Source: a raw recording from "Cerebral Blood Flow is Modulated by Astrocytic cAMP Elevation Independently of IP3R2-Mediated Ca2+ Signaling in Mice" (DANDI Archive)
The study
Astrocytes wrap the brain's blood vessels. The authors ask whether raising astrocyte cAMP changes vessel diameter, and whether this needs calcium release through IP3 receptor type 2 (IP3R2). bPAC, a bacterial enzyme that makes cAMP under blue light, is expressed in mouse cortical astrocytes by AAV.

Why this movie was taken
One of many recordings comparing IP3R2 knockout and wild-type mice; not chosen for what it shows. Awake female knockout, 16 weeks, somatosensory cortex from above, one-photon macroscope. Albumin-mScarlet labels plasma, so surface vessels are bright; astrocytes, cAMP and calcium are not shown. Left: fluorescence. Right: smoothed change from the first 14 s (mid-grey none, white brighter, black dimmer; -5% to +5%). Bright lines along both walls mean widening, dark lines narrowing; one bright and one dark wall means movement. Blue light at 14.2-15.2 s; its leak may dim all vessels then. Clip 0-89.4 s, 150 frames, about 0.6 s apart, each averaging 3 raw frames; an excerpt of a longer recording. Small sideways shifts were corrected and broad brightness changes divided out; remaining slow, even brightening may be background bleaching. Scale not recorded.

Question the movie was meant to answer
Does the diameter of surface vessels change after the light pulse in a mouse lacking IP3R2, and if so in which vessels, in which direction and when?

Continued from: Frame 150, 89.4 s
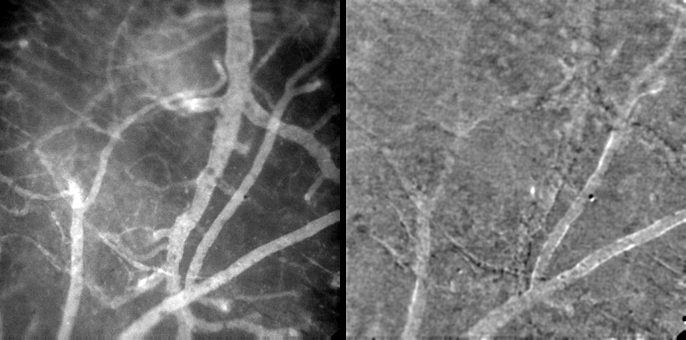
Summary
Pial arteries set inflow through smooth muscle tone, and veins collect the blood afterwards. Four probable arterial segments here (smooth, diagonal and arching vessels, and the trunk) change diameter together throughout. Before the light they widen by 5-8% at 4.8 and 9.6 s, narrow by about 7% at 6.0 and 10.8 s, and begin a stronger dilation at 12.0-12.6 s, ahead of the pulse at 14.2 s. This peaks at about 18% at 16.2-16.8 s, reverses to about 14% narrowing at 19.2 s, and is over by 21.0 s. Larger dilations of 10-15% recur at 26, 48-49, 57, 67 and 74 s, with smaller ones of 3-8% between. Constrictions of 8-11% return at 39.6, 43.8, 52.8, 69.6, 75.6 and 85.8 s. Some dilations come with cortical displacement, suggesting arousal or movement; others probably reflect intrinsic vasomotion. Muscle tone is inferred from diameter; pressure changes could also stretch the walls passively. The central vein shows no clear constriction. It widens by 3-4% at 17.4-18.0 s, probably by passive filling, and its lumen often pales as arterial tone returns. Astrocyte cAMP and calcium remain unseen.

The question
The movie answers this partly. Surface arteries do change diameter after the light in this IP3R2 knockout, in both directions: they finish dilating by 16.8 s, narrow at 18.6-19.2 s, and keep reversing until 89.4 s. The largest dilation and the deepest constriction of the clip both fall within 5 s of the light, so a light effect on either cannot be excluded. The movie does not show that light causes them: about half of the dilation is present before the pulse, there is no step at 14.2 s, the cortex is moving at the same time, and later swings reach 15% wider and 11% narrower. In another recording from this mouse, the arteries also widened by about 20% around the pulse, again with cortical movement, so arousal evoked by or coinciding with the light is as plausible as cAMP. No sustained change appears: average arterial diameter stays within about 4% of baseline in every 10-15 s stretch from 20 s on. The vein changes only slightly. A small, slow effect could be hidden, and one trial cannot test dependence on IP3R2.

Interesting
First, bright pulses run down venules into the central vein, for example at 18.6-19.8, 50.4-51.6, 58.2-59.4 and 75.6-76.8 s. The upstream twigs brighten mostly while the arteries are narrow, and the loop downstream follows about half a second later. Downstream transit is fairly certain; that the pulses are plasma-rich, red-cell-poor blood is a guess. Labelling red cells separately and imaging fast would test it.

Second, the vein's lumen pales as dilations end, as at 50.4, 68.4 and 75.0 s, without clear wall lines. This could mean lower haematocrit, or less light absorption by haemoglobin as oxygenation changes. The timing is moderately secure, the cause open; a slow brightening underneath may be background drift. Multiwavelength reflectance imaging with line-scan red-cell counts could separate them.

Third, dilations may have two drives. Those near 16, 26, 30-38 and 89 s accompany cortical displacement; those at 49, 57 and 84 s show little. Arousal or movement could drive the first kind and vasomotion the second, but confidence is low because displacement is only a proxy, and the dilation around the light began slightly before it. Tracking pupil, whisking and locomotion, with repeated no-light trials, would test this.

